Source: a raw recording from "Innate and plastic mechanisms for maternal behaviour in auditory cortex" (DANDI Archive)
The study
The authors imaged calcium in excitatory or inhibitory neurons of the auditory cortex of female mice, pup-naive or co-housed with a mother and litter, while playing pure tones, recorded pup distress calls, or calls morphed faster or slower. It asks how much cortical sensitivity to pup calls is innate and how experience and oxytocin shape it.

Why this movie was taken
It is one of many recordings made to measure sound responses across animals and sounds; it was not picked for its content and may be uneventful. Mouse EV84 (C57BL/6) is a pup-experienced virgin female; right auditory cortex, in vivo. Two-photon imaging of a calcium indicator (type not recorded) in excitatory neurons; a cell brightens as calcium rises with firing. Pure tones in half-octave steps were played, but sound times are not stored. One grey panel, 232 frames about 0.256 s apart, 0 to 59.14 s, cut from raw frames 300-533 of 1450. Each frame is a centred running mean of 3 (0.8 s), lightly smoothed, with fixed contrast and gamma 0.7; brief events are blurred in time. Motion and bleaching are uncorrected; the picture may be rotated or mirrored. Scale not recorded.

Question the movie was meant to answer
Does calcium change in individual excitatory neurons while tones are played, and if so in which cells, when and for how long?

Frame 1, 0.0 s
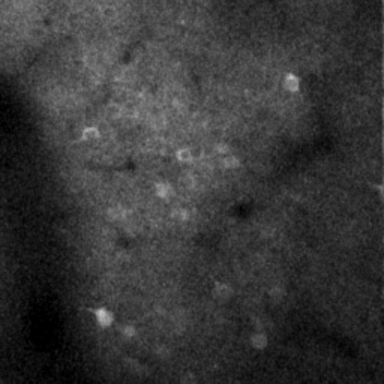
Excitatory neurons of auditory cortex in a living, pup-experienced virgin female are being watched through a calcium indicator. When such a cell spikes, voltage-gated channels admit calcium, the indicator brightens, and the signal fades over a second or so as calcium is pumped out. Sound reaches these cells from the auditory thalamus and through local cortical connections, and inhibitory neurons, unlabelled here, restrain the response. In other work on mouse auditory cortex, each tone drives only a sparse subset of neurons, and neighbours can prefer different frequencies. The tones test which cells respond, though without sound times a rise cannot be tied to a particular tone.

At the start, most of the population sits at low fluorescence. A few somata stand out from a diffuse haze, probably neuropil, the mesh of axons and dendrites. Some are rings with dark centres, as expected when the indicator stays in the cytoplasm and out of the nucleus. Two are brighter and more filled, one with a short process, probably a dendrite. Their brightness could reflect firing, strong expression or poor health; one frame cannot decide. The dark bands and spots are probably blood vessels, or their shadows, which hide any neurons beneath.

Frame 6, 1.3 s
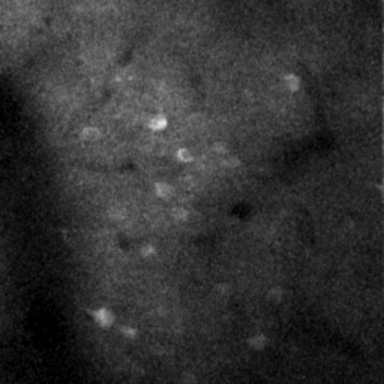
One excitatory neuron, barely above the neuropil at the start, fires, probably in a short burst. Its calcium is rising by 0.3 s, nears its peak by 0.5 s and is still close to it at 1.3 s. Thin processes above and below the soma light up with it, probably dendrites admitting calcium as spikes travel back into them. They fade before the soma, perhaps because thin branches have more membrane per volume and clear calcium faster.

The cell is not alone. The neuropil brightens across the field, peaking near 0.5 s and falling by 1.3 s, as when many axons and dendrites are active together. An arc-shaped neuron near the upper part of the broad dark band peaks at about 0.3 s and then dims, a small ring-shaped neuron rises more weakly, and a soma lower in the group emerges later, from about 0.8 s. Staggered rises in a few cells fit a shared drive such as a tone, or a spontaneous bout of network activity. Outlines soften slightly near 1 s, so a small depth shift may add to the late changes.

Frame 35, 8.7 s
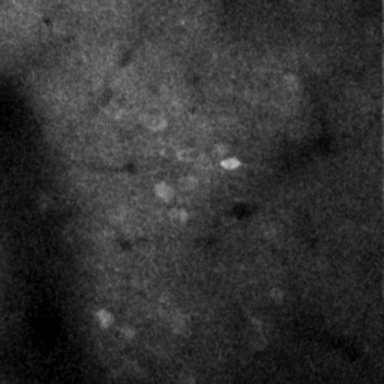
The same neurons fire again about five seconds later, and a spindle-shaped neighbour follows them. The first cell's calcium returns nearly to background by 3.8 s, rises from about 5.2 s to a peak near 5.9 s with its upper process lit, and is faint again by 8.7 s. The neuropil brightens with it by about a tenth, and the arc-shaped neuron again leads, peaking at 5.4 s and clearing over about two seconds. The lower soma of the group returns too, and a ring-shaped neuron appears within the margin of the broad dark band. Several of the same cells recruited in the same order, about 5.1 s apart, suggest a common trigger, most simply a repeated tone, although two events could still be spontaneous. A depth shift alone would not select these cells.

The spindle-shaped neuron, barely visible at 5.1 s, is a ring by 6.1 s, peaks near 6.9 s and holds a plateau until 8.7 s. Its later, longer rise probably reflects continued spiking, or drive that reaches it through a slower network path. Its centre fills in, perhaps from bright cytoplasm above or below the nucleus.

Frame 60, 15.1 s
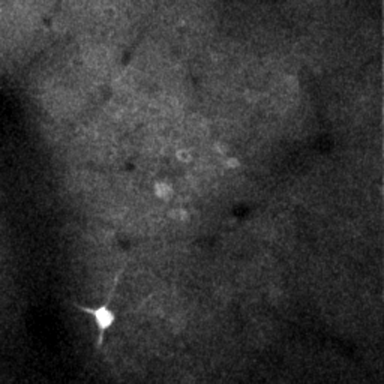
Three excitatory neurons fire in sequence, the last most strongly. The spindle-shaped cell dims by 9.7 s, surges to a peak near 10.5 s with a process lit, then fades to a faint soma by 15.1 s, so its long rise included at least two bouts of firing. The filled neuron in the central group starts about half a second later, peaks near 11.5 s and declines over about three seconds. Both accompany a third neuropil brightening, weak but about 5 s after the last, with a slight rise in the arc-shaped cell. Regular timing fits repeated tones; a changing cast of cells fits different frequencies, since neighbouring neurons in mouse auditory cortex often prefer different ones [PMC7269667].

The other filled neuron, beside the broad dark band, begins only from about 12.3 s, off this rhythm. Its processes show at 13.1 s, and its soma is very bright by 14.1 s and near display saturation from 14.8 s. This build-up suggests sustained or repeated spiking, with calcium entering several dendrites.

Both filled cells can change their calcium, which makes poor health a less likely reason for their resting brightness. A small ring-shaped neuron near the spindle cell brightens from about 14.8 s as the neuropil rises again, so firing is likelier than a focus change.

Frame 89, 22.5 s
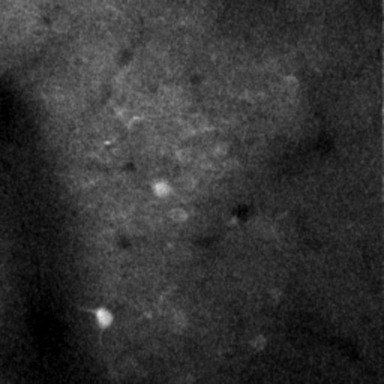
The two filled excitatory neurons are out of step: one recovers while the other fires again. A fourth neuropil brightening peaks near 15.6 s, on the same rhythm of about 5 s, and the arc-shaped and small ring-shaped neurons rise with it. The central filled neuron follows within half a second, peaking at 16.9 s with a dendrite lit. The dendrite is almost gone by about 18 s while the soma stays bright, then the soma nears its earlier level by about 21 s. Tone drive fits this second bout well. No brightening comes near 20.7 s, where the next would fall, so a stimulus that failed to drive these cells, or no stimulus, is possible.

The neuron beside the broad dark band has probably stopped its strong burst. Its upper and lower dendrites fade within about three seconds, but its soma dims slowly and is still bright at 22.5 s. Large cytoplasmic volume and heavy indicator expression, which buffers calcium, could slow this clearance; continued weak spiking could too.

At 22.5 s, fine processes and a bright spot light up above the central group with a small, off-beat neuropil rise. They may be branches of an out-of-plane neuron admitting calcium, although a depth shift could expose them.

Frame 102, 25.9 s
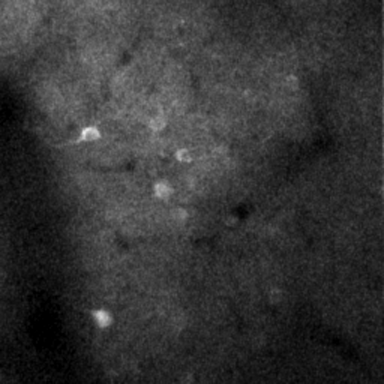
The arc-shaped neuron near the upper part of the broad dark band fires again, in its strongest rise so far, while both filled cells continue to recover. It is invisible against the neuropil at 24.8 s, a ring with a faint process at 25.3 s, and much brighter at 25.9 s. A dendrite lit toward the dark band suggests that spikes are also admitting calcium there. The rise over about a second, even after smoothing, fits a burst of several spikes.

The neuropil brightens with it from about 25.1 s, two beats of the 5 s rhythm after 15.6 s. The small ring-shaped neuron above the central filled cell rises too, and at 25.9 s a soma begins to appear above the central group, where the first responder lies. This is the order seen at 0.3 to 0.8 s and 5.4 to 5.9 s, so shared drive is likelier than coincidence or a depth shift, though a little blurring of other outlines may contribute.

The fine processes seen at 22.5 s strengthen slightly by 23.0 s and are mostly gone by 24.1 s, a time course that fits dendritic calcium clearing.

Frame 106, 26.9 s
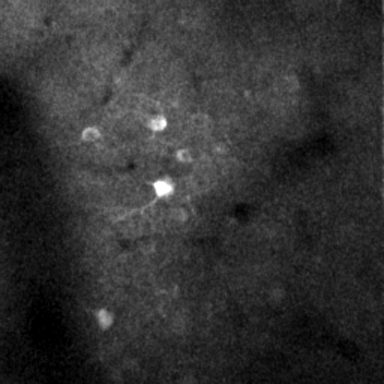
Two excitatory neurons fire almost together, half a second after the arc-shaped neuron. The soma that had just appeared above the central group brightens sharply by 26.1 s, with processes lit above and below. It occupies the first responder's place and lights the same dendrites, so it is that cell bursting again. By 26.9 s its processes have faded while its soma stays bright, as in its earlier bursts.

The central filled neuron starts rising by 26.1 s and climbs to its strongest response so far, with a long dendrite filling from 26.4 s. This suggests a larger or longer burst, though display saturation hides its peak. The neuropil also peaks, near 26.1 s, about a tenth above its level before. The rises fall on the rhythm of about 5 s seen earlier, which favours a timed drive such as a tone over a chance network bout; smoothing hides which of the two fired first.

The arc-shaped neuron is near its peak from 25.9 to 26.4 s, and its dendrite clears before its soma. The lower filled cell keeps dimming, so a depth shift alone cannot explain these selective rises.

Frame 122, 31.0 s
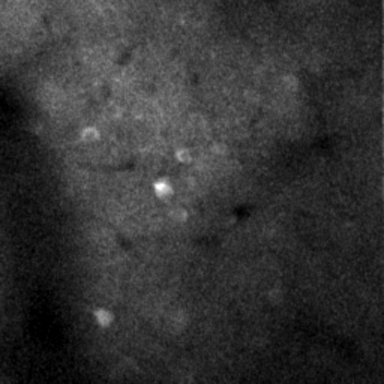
The excitatory neurons that burst around 26 s clear their calcium at different rates, and the arc-shaped cell near the upper part of the dark band then fires again. That cell and the first responder fade most of the way to neuropil level by 28.9 s, so their bursts had probably ended. The central filled neuron stays near display saturation until about 28.9 s and is clearly declining by 31.0 s. Continued spiking could prolong its signal, as could a large calcium load or heavy indicator buffering.

Its long dendrite weakens by 28.2 s and is gone by 28.9 s, just as a process on the opposite side of the soma appears, lasting to 29.7 s. This exchange suggests a small shift in focus bringing another dendrite into view, rather than calcium clearance alone.

The arc-shaped neuron returns from about 30.5 s as a ring with a faint process. The neuropil of the upper field brightens with it and peaks near 31.0 s, one beat after 26 s. This timing makes a weaker new burst the better reading, although small changes in other outlines show that focus may contribute.

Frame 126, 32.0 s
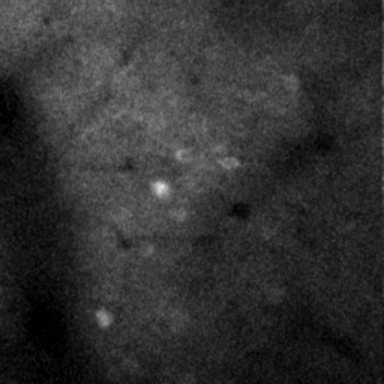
The arc-shaped neuron clears its small burst and the spindle-shaped neuron begins to fire. The arc-shaped cell falls to half its peak by 31.5 s and is almost lost in the neuropil at 32.0 s. Its modest rises at 5.4 and 15.6 s also halved within about a second, so clearance can explain the speed. Only its much larger load at 26 s took longer to disappear.

The spindle-shaped neuron climbs from 31.7 s and is clearly outlined at 32.0 s, within a second of the neuropil brightening at 31.0 s. The steady rise in one cell favours firing. A faint soma below the central group also rises from about 31.2 s; the same cell appeared a second or less after the neuropil brightenings at 0.5 and 5.6 s, so it too is probably active, with a later onset.

Vessel-like shadows change shape and the small ring opens into a C near 31.7 s, so the tissue probably shifted slightly in depth as well, which may have hastened the arc-shaped cell's loss. The central filled neuron keeps dimming as calcium clears.

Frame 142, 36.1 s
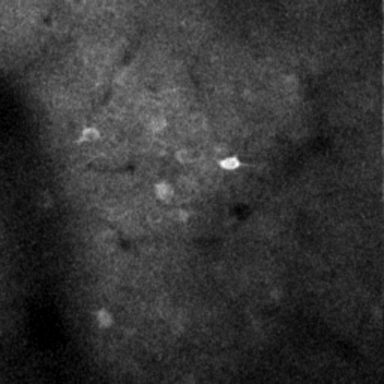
The spindle-shaped neuron fires two bursts about three seconds apart, the first continuing the rise that began near 31.7 s. By 32.8 s its cytoplasm is near display saturation around a darker nucleus, with a thin process lit. Both dim over the next two seconds, the process first, then both brighten again between 35.3 and 36.1 s, before the soma had fully recovered. The fast rises and slower decays fit brief spike bursts followed by calcium clearance.

The arc-shaped neuron near the upper part of the dark band is absent at 35.3 s and a clear ring with a process at 36.1 s. The neuropil brightens at the same time, and the first responder starts to emerge at 36.1 s. These rises fall one beat of the 5 s rhythm after 31.0 s, so a new shared drive, most simply a tone, is likelier than a depth shift. The spindle cell joins within the rise this time, whereas its burst at 32.8 s came later, so its latency or its drive differs between events.

Fine processes in the upper field brighten at 32.8 s and fade by about 34 s. They lie where processes lit near 6.9 s, also just after a spindle cell burst, perhaps belonging to an out-of-plane neuron. The central filled neuron keeps dimming slowly.

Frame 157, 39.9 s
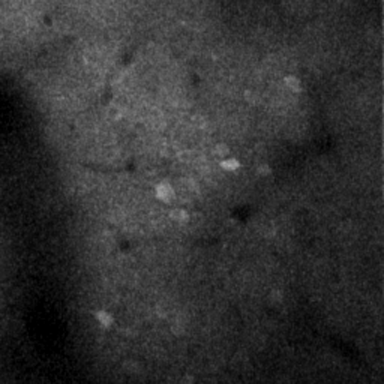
The strongly active excitatory neurons are returning toward rest, while the first responder fires once more, weakly. Its calcium is already rising at 36.1 s, stays near its modest peak from 36.6 to 37.6 s with its upper process lit, and is lost in the neuropil by 39.4 s. The peak is about half that of its 26 s burst, suggesting fewer spikes. Its rise begins while the spindle-shaped neuron is at its peak and half a second after the arc-shaped neuron's, the same lag as in earlier events, so one brief drive could serve all three with different latencies. The ring within the margin of the dark band and the soma below the central group also brighten by 36.6 to 37.1 s, as they did after 5.6 s.

The arc-shaped neuron fades within about two seconds, as small calcium loads did before. The spindle cell's calcium falls quickly, its thin process fading before the soma, then rebounds slightly at 39.2 s. A short process below it shows at 38.7 to 39.4 s; a weak extra burst or a focus change could explain both. The two filled neurons hold roughly steady, with no strong new burst evident.

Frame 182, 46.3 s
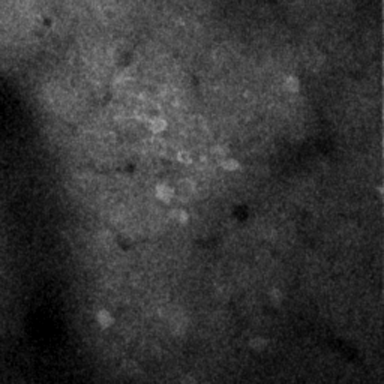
Excitatory neurons take turns again: one in the upper field, away from the central group, fires first, then the spindle-shaped neuron. The upper cell's calcium jumps from about 40 s, peaks near 40.7 and again near 42 s, and is only about half cleared by 43.6 s, so at least two bouts of spiking are likely. The spindle cell rises modestly at 43.0 s and again near 44.3 s, to about half its strongest level, with its thin lateral process visible, then fades by 46.3 s. No neuropil brightening comes near 41.2 s, where the rhythm of about 5 s would place one, so these rises may be spontaneous or driven by a sound that few local cells prefer.

Between these bursts, fine branches light up at 42.0 s and are almost gone a second later, with no matching soma. Those above the central group trace the pattern lit near 23 s, so an out-of-plane neuron has probably been active both times, its thin branches clearing calcium quickly.

At 46.3 s the neuropil brightens again, nine beats after the start, and the first responder reappears as a ring with a process lit, with the small ring-shaped neuron below it. Timed drive fits better than a depth shift. Neither large filled cell shows a clear new burst.

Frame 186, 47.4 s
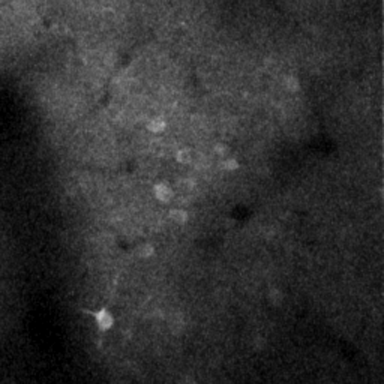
The filled excitatory neuron beside the broad dark band fires again, its first clear burst since about 15 s. Its soma begins to brighten at 46.9 s, then climbs steeply through 47.4 s. A process toward the dark band strengthens, and fainter ones appear above and below, so calcium is probably entering several dendrites as spikes travel back into them. The signal is still rising, which fits a multi-spike burst.

The first responder, the upper of the two rings seen at 46.3 s, peaks near 46.8 s, then dims as the filled cell surges. Its process fades before its soma, as in earlier bursts, and it peaks half a second after the neuropil, its usual lag. The filled cell starts within this same event, although its previous burst began well off the rhythm, so shared drive is possible but not established.

A faint soma emerges between the two filled cells by 46.9 s and persists. It is the lower soma of the group that also rose after the brightenings at 0.5, 5.6, 31.0 and 36.3 s, so late-onset firing is likelier than a change in focus. The central filled cell shows no clear new burst.

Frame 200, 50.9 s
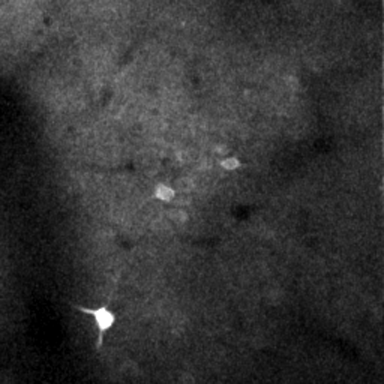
The filled excitatory neuron beside the broad dark band fires its longest burst of the movie, and as its upper dendrite recovers, two cells of the central group start to fire. Its soma is brightest at the dendrite base at 47.9 s, then fills in and nears display saturation from about 48.6 s through 50.9 s. Its long upper dendrite is strongest at 48.4 to 49.2 s, then fades, while the processes toward the dark band and below stay bright. Firing has probably slowed, with the thin branch clearing first; a small tilt in focus could also dim it alone. A short oblique process nearby appears and fades with it. It also lit during this cell's burst near 14.6 s, which supports its being another dendrite of the same cell.

The spindle-shaped neuron rises from about 50.4 s and the central filled neuron from 50.7 s, both strongly by 50.9 s, as the neuropil begins its next timed brightening. Shared drive fits. The tissue jerks sideways briefly near 50.2 s, but the rises outlast that movement.

The first responder fades over about a second and a half, as calcium clearance would produce. The faint soma between the filled cells fades with a similar time course and is nearly gone by about 49 s.

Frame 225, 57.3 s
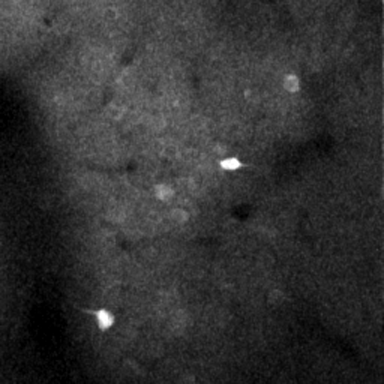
The spindle-shaped excitatory neuron fires repeatedly as the filled cell beside the broad dark band recovers. A strong neuropil brightening peaks near 51.5 s, on the rhythm. With it the central filled neuron peaks at 51.5 s, the first responder at 52.0 s, its usual half-second later, and the arc-shaped neuron and the ring within the dark band rise weakly. The first responder has lost about half its signal by 53.0 s. The spindle cell peaks at 51.5 s and higher at 52.7 s, partly recovers by 54.3 s, then climbs to saturation from 56.3 s with its lateral process lit, in a stronger or longer burst. The filled cell's lower dendrite fades by about 54 s, but its soma visibly dims only by 57.3 s, so somatic calcium again outlasts dendritic calcium.

Fine branches above the group light up at 53.0 to 54.3 s in the pattern seen near 23 and 42 s, probably one out-of-plane neuron active again, about two seconds after the neuropil peak.

A process beside the central filled cell appears near 52.7 s and again at 56.3 s, while that soma is dimming, so it may belong to another neuron. The upper-field neuron that fired near 41 s bursts again from 56.3 s, peaking near 57.1 s, with a weak timed neuropil rise.

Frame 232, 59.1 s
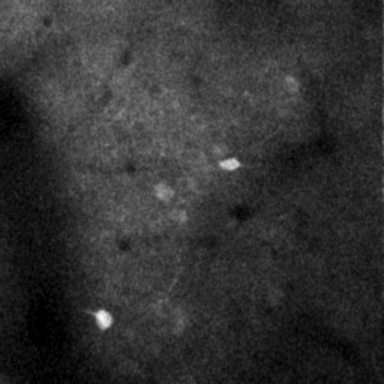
The active excitatory neurons clear their calcium as the recording ends, while a thin branched process lights up below the central group. The spindle-shaped neuron falls steadily from near saturation after 57.3 s and its lateral process almost disappears, so its strong burst has probably ended. The upper-field neuron has lost about half its signal by 59.1 s, as after a short burst. The filled cell beside the broad dark band continues its slow recovery, with some process signal remaining.

The branched process emerges at 58.4 s, is clearest at 58.6 to 58.9 s with a bright spot near its branch point, and weakens slightly by 59.1 s. A process at this site also showed near 16.9, 28.4 and 53.5 s, so it is a real dendrite or axon that brightens repeatedly. No soma brightens with it. Calcium entry in an out-of-plane neuron fits, and small depth shifts could also expose it.

Across the movie, a few neurons show staggered calcium rises lasting seconds. Many begin with a neuropil brightening that returns about every 5.1 s, the pattern expected of repeated tones; without sound times, no rise can be assigned to a particular tone.

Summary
Excitatory neurons of auditory cortex integrate thalamic and local cortical input. When they spike, calcium enters through voltage-gated channels and brightens the indicator, then clears over seconds. Here a small set of cells fired in bouts, many of them gathered around a regular beat. The neuropil brightened by about 3 to 16% near 0.5, 5.6, 10.2, 15.6, 26.1, 31.0, 36.3, 46.3, 51.5 and 56.6 s: ten of twelve positions on a cycle of 5.1 s, missing only near 20.7 and 41.2 s. The arc-shaped neuron near the upper dark band led at 0.3, 5.4, 10.5 (weakly), 15.6, 26, 31.0, 36.1 and 51.5 s (weakly). The first responder followed by about half a second at 0.8, 5.9, 26.6, 36.6 and 52.0 s, and fired without the arc-shaped cell at 46.8 s. The central filled neuron peaked at 11.5, 16.9, 26 to 29 and 51.5 s. The spindle-shaped neuron burst repeatedly (about 7, 10.5, 33, 36, 43 to 44 and 51 to 57 s), with varying lag. The filled neuron beside the dark band fired near 15 s and for longer from 47 to 51 s, and was still bright at 59.1 s. Small shifts of the tissue, as near 31.7 and 50.2 s, also changed outlines.

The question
This movie answers the question largely for which cells, when and for how long, and only indirectly for sound. Calcium clearly changes in individual excitatory neurons, for about one to several seconds per bout and longer in the filled cells. Of 48 rises detected in nine neurons, 31 began within the same one-second part of the 5.1 s cycle, where about ten would be expected by chance. Two of three other tone recordings from this study, one in another mouse, brighten at the same interval and the same point in their raw-frame count; two pup-call recordings do not show this interval. A tone every 5.1 s is therefore the likeliest cause, with different cells joining as frequency changes. It remains an inference, because sound times are not stored, and pure tones can also trigger whisker and body twitches that accompany arousal [PMC13326863]. The filled cell beside the dark band began its first burst about two seconds off the beat, and the upper-field cell fired near 41 s without a neuropil rise, so some activity may be spontaneous. Smoothing and saturation limit onset times and peak sizes.

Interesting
1. Cells kept an order within events: the arc-shaped neuron led the first responder by about half a second. Different input paths or a late network phase could cause this. The order is clear; the cause is not. Faster imaging with logged sound times would test it.

2. Dendritic calcium often faded before somatic calcium (15 to 22 s, 49 to 54 s). Thin branches may clear calcium faster, or spikes may stop invading them. I am fairly sure of the order, not the cause. Fast volumetric imaging of soma and dendrites, with spike recording, would test this.

3. The filled neurons stayed bright for many seconds after bursts. Heavy indicator buffering, nuclear indicator or continued weak firing could explain this; in other cortex, neurons whose nuclei fill with GCaMP show abnormal calcium activity [PMC9699699]. Cell-attached recording alongside a calcium-independent expression marker would separate these explanations.

4. The same fine branches lit repeatedly without a matching bright soma: one set near 23, 42 and 54 s, another near 17, 28, 53.5 and 58.6 s. Recurrence favours real activity in out-of-plane neurons, although depth shifts could help expose them. Motion-corrected volumetric imaging with a structural label could trace each branch to its soma.

